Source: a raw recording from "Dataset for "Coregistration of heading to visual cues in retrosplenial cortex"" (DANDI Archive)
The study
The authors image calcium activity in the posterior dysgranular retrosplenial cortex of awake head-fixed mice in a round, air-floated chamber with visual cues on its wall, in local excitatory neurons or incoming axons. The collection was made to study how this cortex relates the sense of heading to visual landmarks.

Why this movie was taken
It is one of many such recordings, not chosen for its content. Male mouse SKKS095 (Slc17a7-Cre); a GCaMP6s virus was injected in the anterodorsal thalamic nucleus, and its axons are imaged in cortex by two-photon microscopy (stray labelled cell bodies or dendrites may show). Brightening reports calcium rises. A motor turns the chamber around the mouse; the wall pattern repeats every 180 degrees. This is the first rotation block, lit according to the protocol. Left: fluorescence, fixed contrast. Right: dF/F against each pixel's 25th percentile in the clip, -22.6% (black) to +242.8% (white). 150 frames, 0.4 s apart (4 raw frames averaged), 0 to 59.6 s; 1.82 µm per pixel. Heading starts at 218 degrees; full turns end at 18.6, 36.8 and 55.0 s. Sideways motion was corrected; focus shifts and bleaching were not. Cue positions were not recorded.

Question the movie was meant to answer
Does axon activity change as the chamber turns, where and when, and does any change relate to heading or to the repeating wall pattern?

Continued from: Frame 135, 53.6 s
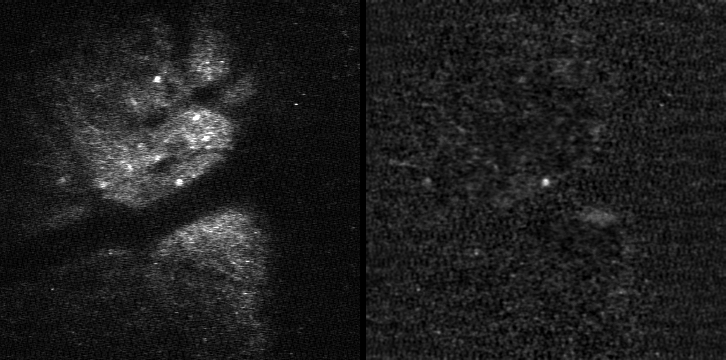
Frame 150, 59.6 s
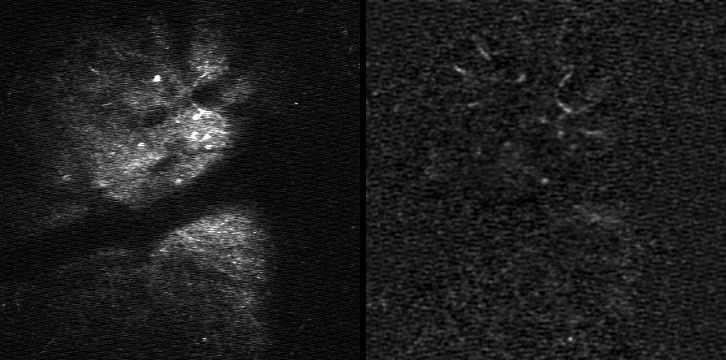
Thalamic fibres in both patches fire again, clear their calcium, and a different set appears as the movie ends. By 54.4 s a long, beaded strand near the top of the upper patch, probably an axon with boutons, is bright with an oblique fibre and a short strand at the lower patch's outer side. They stay bright at 55.6 s, although the lower patch's edge shifts in brightness, then fade through 56.8 s and are nearly gone by 58.4 s, as GCaMP6s clearance would allow.

All three follow paths that were bright at 20.4 to 21.2 s, almost two turns earlier. The two peaks are about 45 degrees apart in heading, and the set stayed dark near 38 s, between them, so this is recurrence without clear tuning.

At 59.6 s a curved fibre beside the vessel shadow and scattered upper-patch segments are bright. Texture and shadow outlines have changed too, so a new plane may be revealing calcium-loaded branches.

Across the turns, one vertical lower-patch fibre peaked near the same heading at 6.4 and 43.6 s, skipping the turn between, while other sets recurred after intervals from about 3 s to almost two turns. With depth and possible arousal also varying, neither heading tuning nor wall-repeat tuning is established.

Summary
Anterodorsal thalamic axons deliver a heading signal to retrosplenial cortex. In other work many of its cells favour one heading, and with the head fixed, vision must largely update that signal. Here GCaMP6s reports brief calcium rises in separate fibres, divided by near silence. A branched arbor and lower-patch strands rose at 2.0 s, and many fibres were bright at 5.6 to 6.8, 8.8 to 10, 14.4 to 16 and 20 s. Several of these were the same fibres firing again: the upper branches at 9 and 14.4 s, and a straight fibre beside the dark band with a beaded fibre edging the lower patch at 10.0, 15.6, 20.0 and 22.8 s. Further episodes came at 26.4, 28.4, 33.2, 38.0, 40.8, 49.2 and 54.4 s; most fibres halved in 1 to 2 s as GCaMP6s cleared. Fibres were almost silent at 36.0 and 50.8 s. Tissue displacements brightened the patch margins at 20.8 s and repeatedly from 34.8 to 56 s, probably as the mouse moved, and the plane drifted slowly after about 20 s. At 59.6 s a curved fibre and scattered segments were bright.

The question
Partly. Fibre activity clearly changes during rotation, in both patches: compare 16.4 s with the quiet frames at 36.0 and 50.8 s. It is not consistently tied to heading. Fibres that can be followed by their paths fired at scattered headings: the straight and beaded pair rose four times within 13 s, over about 260 degrees, and not on later turns. Sets active at 5.2, 23.2 and 41.2 s, or at 14.4 and 33.2 s, one turn apart, are largely different fibres. The best heading match is one vertical lower-patch fibre at 6.4 and 43.6 s, two turns apart and within about 15 degrees, but it was dark on the turn between. No wall repeat holds either: the 40.8 and 49.2 s sets differ. In another recording from this mouse one branching set did fire twice half a turn apart, but not on the next two half turns. Three turns, shifting depth, possible arousal and no stationary control leave weak tuning possible.

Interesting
1. The straight fibre, the beaded edge and oblique branches atop the lower patch rise and fall almost identically four times. They could be branches of one axon or share one drive; I am confident that they are coactive, not of the cause. Tracing them in a depth stack, and longer recordings with the chamber still, would separate these.

2. The rises at 40.8 and 49.2 s each follow a displacement peak by 1.2 s. Movement might excite these inputs, but displacements are so frequent then that two cases are weak evidence, and focus also changes. Filming the face, pupil and limbs, with a calcium-insensitive channel, would separate firing from motion.

3. Smooth upper branches converge on one spot at 14.4 to 16.4 s, while the lower-patch fibre is beaded. The first may be a dendritic tuft of a stray labelled cortical cell, the second an axon with boutons. I am unsure of the first and fairly confident of the second. A depth stack tracing branches to any cell body, or post-mortem staining for dendritic and presynaptic markers, would decide.

